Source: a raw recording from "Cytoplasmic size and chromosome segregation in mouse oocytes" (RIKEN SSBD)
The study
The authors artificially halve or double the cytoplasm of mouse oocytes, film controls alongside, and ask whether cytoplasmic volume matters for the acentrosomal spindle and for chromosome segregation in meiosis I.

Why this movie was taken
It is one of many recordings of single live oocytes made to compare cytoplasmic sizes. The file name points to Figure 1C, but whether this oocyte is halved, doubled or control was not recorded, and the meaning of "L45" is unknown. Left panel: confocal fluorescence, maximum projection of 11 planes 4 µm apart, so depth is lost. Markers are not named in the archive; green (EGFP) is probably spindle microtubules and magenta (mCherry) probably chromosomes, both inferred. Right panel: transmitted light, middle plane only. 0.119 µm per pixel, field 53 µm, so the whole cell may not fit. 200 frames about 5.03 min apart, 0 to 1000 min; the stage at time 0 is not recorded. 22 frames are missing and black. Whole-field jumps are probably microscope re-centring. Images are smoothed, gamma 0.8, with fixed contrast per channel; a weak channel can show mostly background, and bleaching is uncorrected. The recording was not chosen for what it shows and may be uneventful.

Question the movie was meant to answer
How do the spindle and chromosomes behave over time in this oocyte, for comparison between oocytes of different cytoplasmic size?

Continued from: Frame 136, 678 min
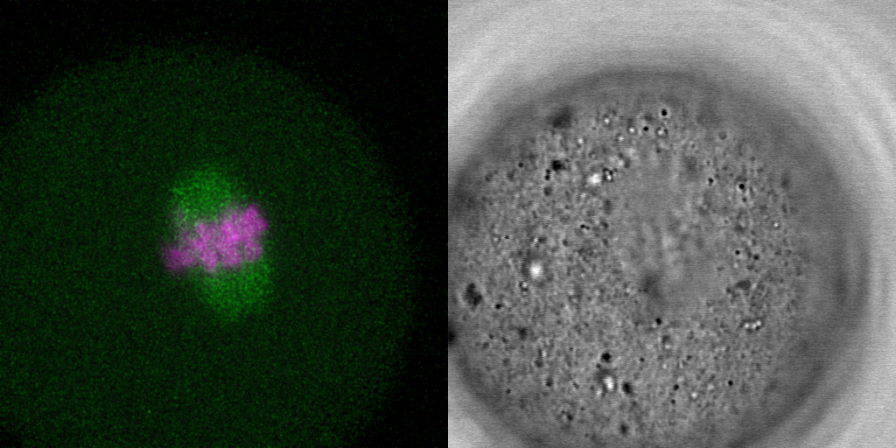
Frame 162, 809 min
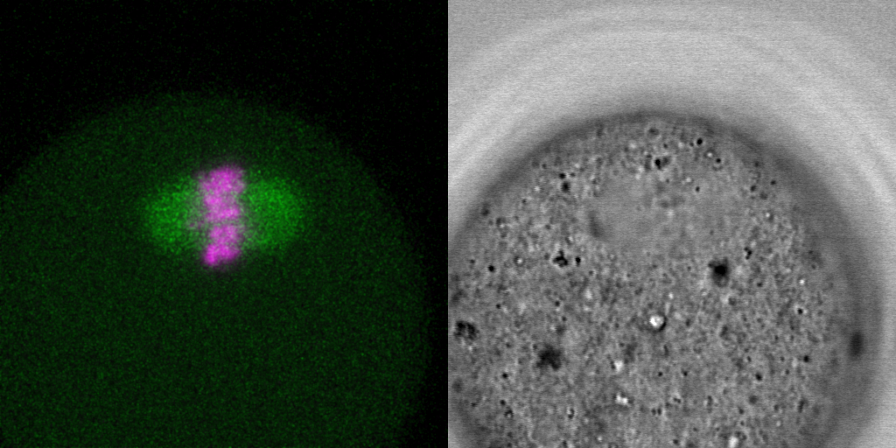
The oocyte holds a metaphase II-like state, and its plate now looks tighter. The chromosomes fan out at times from 698 min into separate bodies, covering about 11 by 12 µm at 744 min, then return to a band by 764 min. The spindle appears only about 17 µm long at 744 min, so tilting of a disc-shaped plate probably explains most of the spread. At 809 min a straight plate about 12 by 5 µm crosses a 20 µm barrel, without the earlier protrusion. No sets separate about 395 min after anaphase I, consistent with cytostatic arrest.

The axis turns mainly one way until 744 min, then back through roughly 160° in projection. The projected offset rises to about 14 µm at 744 min, falls to 2–3 µm at 764 min, then is back at 12–14 µm from 779 to 809 min on a different flank. These reversals, with changing organelle patterns, favour cell rotation that carries a peripheral spindle across the face of the oocyte over steady migration. At 809 min the axis parallels the nearest cortex, with the plate's edge about 6 µm away. Actin flow maintains such placement in other oocytes (PMC8448345); a fixed cortical position is not demonstrated here.

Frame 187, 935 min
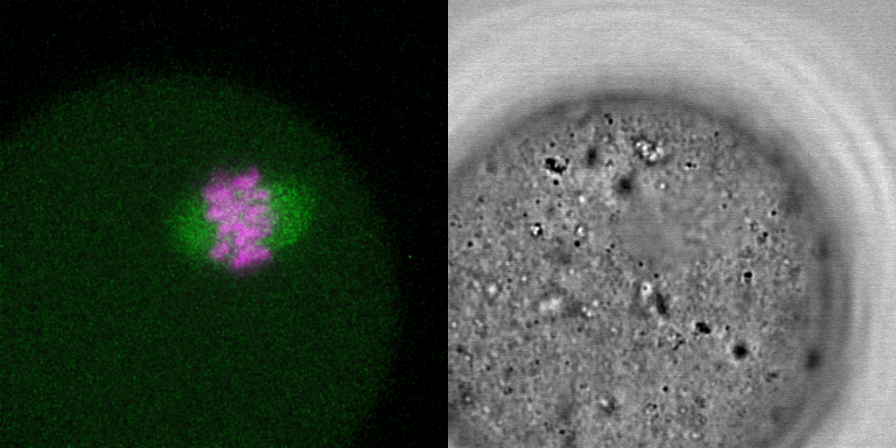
The oocyte still holds its dyads on the metaphase II spindle, about 520 min after anaphase I, consistent with the continuing cytostatic arrest expected in a mouse oocyte without sperm or other activation. At 829 min the chromosomes spread into strands along the axis, but by 849 min they again form a band 5–6 µm thick across a barrel about 20 µm long. By 935 min the array is nearly 8 µm thick, while the barrel appears only 17–18 µm long. That pairing fits a tilted disc-shaped plate; slight loosening is possible, but no two sets separate.

By 849 min the spindle shifts around the periphery, its axis turning by a similar angle, roughly 50°, and staying nearly parallel to the cortex, as whole-cell rotation would produce. It then turns back by about 60° with little net change in position, so that by 894 min one pole points toward the cortex. Between 879 and 884 min nearly 30° of this turn comes while the organelles keep their arrangement, rotating by only about 3°, so at least part of it is the spindle turning within the cell. The offset stays mostly between 12 and 16 µm, more stable than before, suggesting that the spindle remains peripheral.

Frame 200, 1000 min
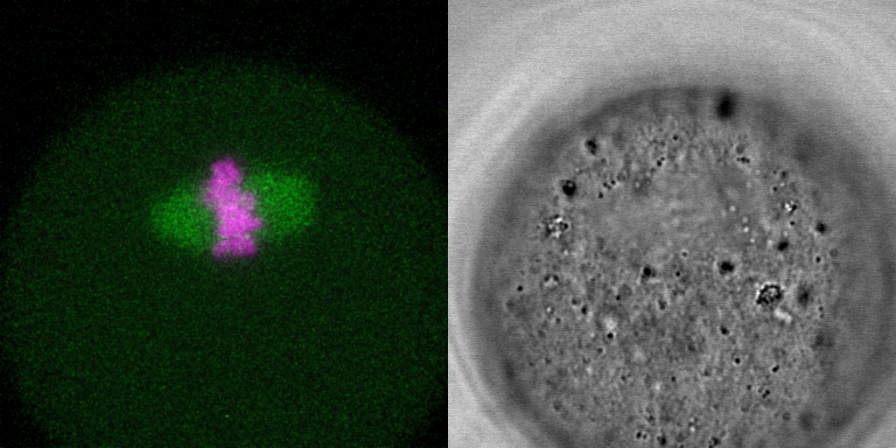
The oocyte ends the recording still holding its dyads at the metaphase II equator, about 585 min after anaphase I, with no separation of sister sets. This duration suits cytostatic arrest, though neither Emi2 activity nor egg activation was tested. The thick array of 935 min tightens by 945 min, then alternately broadens and narrows; at 1000 min it is about 12 µm long and 5 µm thick in a 20 µm barrel. Such reversibility argues against progressive loss of alignment. Tilt explains much of it, but at 990 min the band is broad while the barrel remains about 20 µm long, so small poleward movements of some dyads probably contribute.

The spindle shifts around the periphery until its axis again lies roughly parallel to the nearest cortex. It rocks by about 20° at 990 min and back while the organelles rotate by only about 3°, so the spindle rocks within the cell rather than being carried by it. Its projected offset falls from about 14 to 10 µm, with a dip to about 8 µm at 970 min, weakening the earlier suggestion of stable peripheral placement. The organelle pattern changes around that dip, so cell rotation may explain it; true inward migration is not shown.

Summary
A mouse oocyte divides without centrosomes: microtubules assemble around its chromosomes, become bipolar and segregate homologues into a small polar body. This oocyte's germinal vesicle breaks down between 5 and 10 min, probably driven by Cdk1. By 55 min condensed chromosomes sit in a microtubule mass. They form a ring by 101–106 min that persists as a loose outer rim to about 141 min, then appears to turn edge-on, and they lie across a barrel-shaped bipolar spindle by 201 min. A metaphase plate is clear at 241 min and persists, through tilting and displacement toward the cortex, to 407 min. The sets are separating at 417 min and well apart by 422 min, and a polar body is extruded by about 452 min. A midbody-like bead marks the narrowing bridge at 472–487 min; the microtubule link is almost lost by 497 min and undetectable by 513 min. Without forming a nucleus, the oocyte builds a second spindle, flanked by two microtubule-rich ends at 543 min and clearly bipolar by 588 min. It then holds a metaphase II-like state, without sister separation, until 1000 min, as expected of cytostatic arrest.

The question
The movie answers partly. It shows the sequence of spindle and chromosome behaviour clearly: breakdown (5–10 min), bipolarity (171–201 min), plate (241 min), anaphase I (407–422 min) and metaphase II-like hold (588–1000 min). Anaphase comes about 400–410 min after breakdown, with a meiosis I spindle of roughly 21–23 µm. A few chromosomes trail at 417 min but none lags at 422 min; chromosomes could not be counted in each set, so accurate segregation is not established. The effect of cytoplasmic size remains unanswered: a diameter near 57 µm suits a halved oocyte, but treatment is unrecorded and this is one cell. Marker identities are also inferred.

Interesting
1. The polar body is large (about 19 by 25 µm at 452 min), and its separate chromosomes lie over microtubules at 538–563 min. Anaphase begins roughly parallel to the cortex, with two protrusions of which one becomes the polar body; another oocyte of this set also divides from a roughly parallel spindle and makes a large polar body. Such an orientation may enlarge the polar body and let it retain M-phase activity. The size is fairly certain; the cause is a guess. Three-dimensional volumes across cytoplasmic sizes and a Cdk1 sensor in polar bodies would test it.

2. The ring at 101–106 min gains inner chromosomes but keeps its rim, then narrows in one direction only before the bipolar spindle is seen side-on. This suggests a loose belt turning relative to the viewer rather than one that dissolves; confidence is moderate. Full three-dimensional kinetochore tracking, with and without Kid, could decide.

3. The metaphase II spindle and plate turn together by about 40° between 673 and 683 min while organelles keep their arrangement, and again by 15–30° at 879–884 and 985–995 min while organelles rotate by only about 3°. The spindle therefore probably turns within the cell. Confidence is moderate, because out-of-plane tilt remains possible, and the crossings of the projected cell centre at 653 and 764 min look more like rotation of the cell. Tracking spindle, organelles and cortex in three dimensions, before and after actin inhibition, would test this.

